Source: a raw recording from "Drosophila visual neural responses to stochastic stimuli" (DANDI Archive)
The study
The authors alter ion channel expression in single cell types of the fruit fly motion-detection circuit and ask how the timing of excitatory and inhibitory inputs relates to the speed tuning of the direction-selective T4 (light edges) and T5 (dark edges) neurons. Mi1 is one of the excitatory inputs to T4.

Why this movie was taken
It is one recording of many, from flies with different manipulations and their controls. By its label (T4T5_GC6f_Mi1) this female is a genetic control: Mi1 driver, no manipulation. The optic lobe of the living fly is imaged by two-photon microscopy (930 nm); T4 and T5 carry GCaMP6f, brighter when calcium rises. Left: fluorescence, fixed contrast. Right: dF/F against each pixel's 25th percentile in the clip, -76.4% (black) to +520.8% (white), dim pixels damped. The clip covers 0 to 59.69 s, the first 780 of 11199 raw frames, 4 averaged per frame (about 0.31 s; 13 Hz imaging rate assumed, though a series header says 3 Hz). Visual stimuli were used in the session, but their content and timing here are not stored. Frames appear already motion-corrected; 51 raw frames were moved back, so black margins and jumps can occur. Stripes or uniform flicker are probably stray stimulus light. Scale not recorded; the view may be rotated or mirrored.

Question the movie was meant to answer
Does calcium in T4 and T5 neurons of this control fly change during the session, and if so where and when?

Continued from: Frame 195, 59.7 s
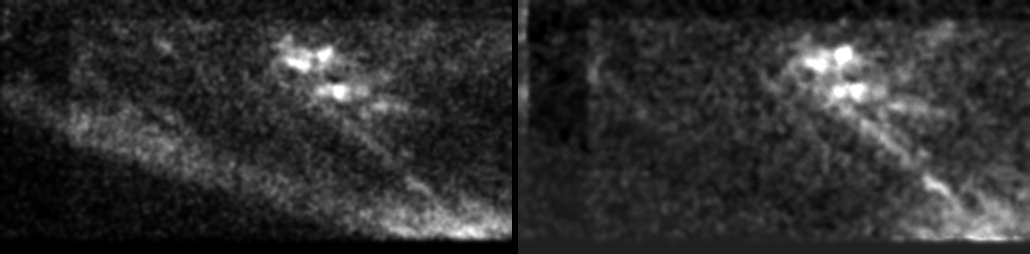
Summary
T4 and T5 compare excitatory and inhibitory inputs from neighbouring points in visual space; GCaMP6f reports their calcium. In this control fly, waves of calcium crossed them and each stretch returned to rest within about a second. The first response ran from 8.9 to 14 s: the band's near half rose, then a bright stretch swept from the far end toward the near end at about three times resting signal, with fibres and an arbor lighting in step. A weaker wave in the same direction at 23.1 to 25 s lit arbors and fibres but little of the band. From 32.9 to 35.1 s a strong wave ran near to far, followed by the near half at 36.0 to 38.8 s, reversing the first order. A weak near-to-far wave followed at 45.2 to 48 s, and from 57.5 s the first sequence began again, 48 s later. Between waves the tissue was near rest.

Tissue movement is not the main cause. The persistent spot kept its place through the sweeps and its brightness through the first two. Empty margins grew and shrank with the position of the bright stretch, as if automatic alignment had followed it. Five other flies of the dataset burst at nearly the same times, most clearly near 12 and 34 s, without such margins. Slow focal drift is real, as the spot faded after about 25 s.

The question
Yes. Calcium clearly changes in T4/T5 processes, locally and briefly, at 8.9 to 14, 23.1 to 26, 32.9 to 38.8, 45.2 to 48 and 57.5 to 59.7 s, in the band, in fibres running to it and in arbors away from it. These are very probably visual responses: they recur at fixed times across flies and coincide with changes in a haze over unlabelled tissue, probably stray stimulus light, which rose at about 8 to 13, 32 to 37 and from 57 s and fell at about 22 to 27 and 44 to 50 s. Steady bright or dark periods evoked no sustained response, and never did the whole band rise at once. The stimulus log is missing, so edge type and direction are inferred.

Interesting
First, the waves reverse direction. Light edges moving one way and then the other would do this in a columnar map of visual space. I am fairly confident of the order and less so of the stimulus; the stimulus log and receptive-field mapping would settle it.

Second, the band responds strongly when the haze brightens (dF/F above 2) and weakly when it darkens (about 0.5), while arbors away from it respond to both. The band is therefore probably the innermost medulla layer with T4 dendrites, and the arbors lobula plate terminals of T4 and T5. This rests on one minute and one plane; T4- and T5-specific drivers would test it.

Third, each fibre lights with the stretch of band it points toward, and with an arbor at 11.7 to 12.3, 34.2 and 59.4 s, as expected of T4 cells linking medulla and lobula plate. Continuity is not resolved; photoactivating single cells would show it.

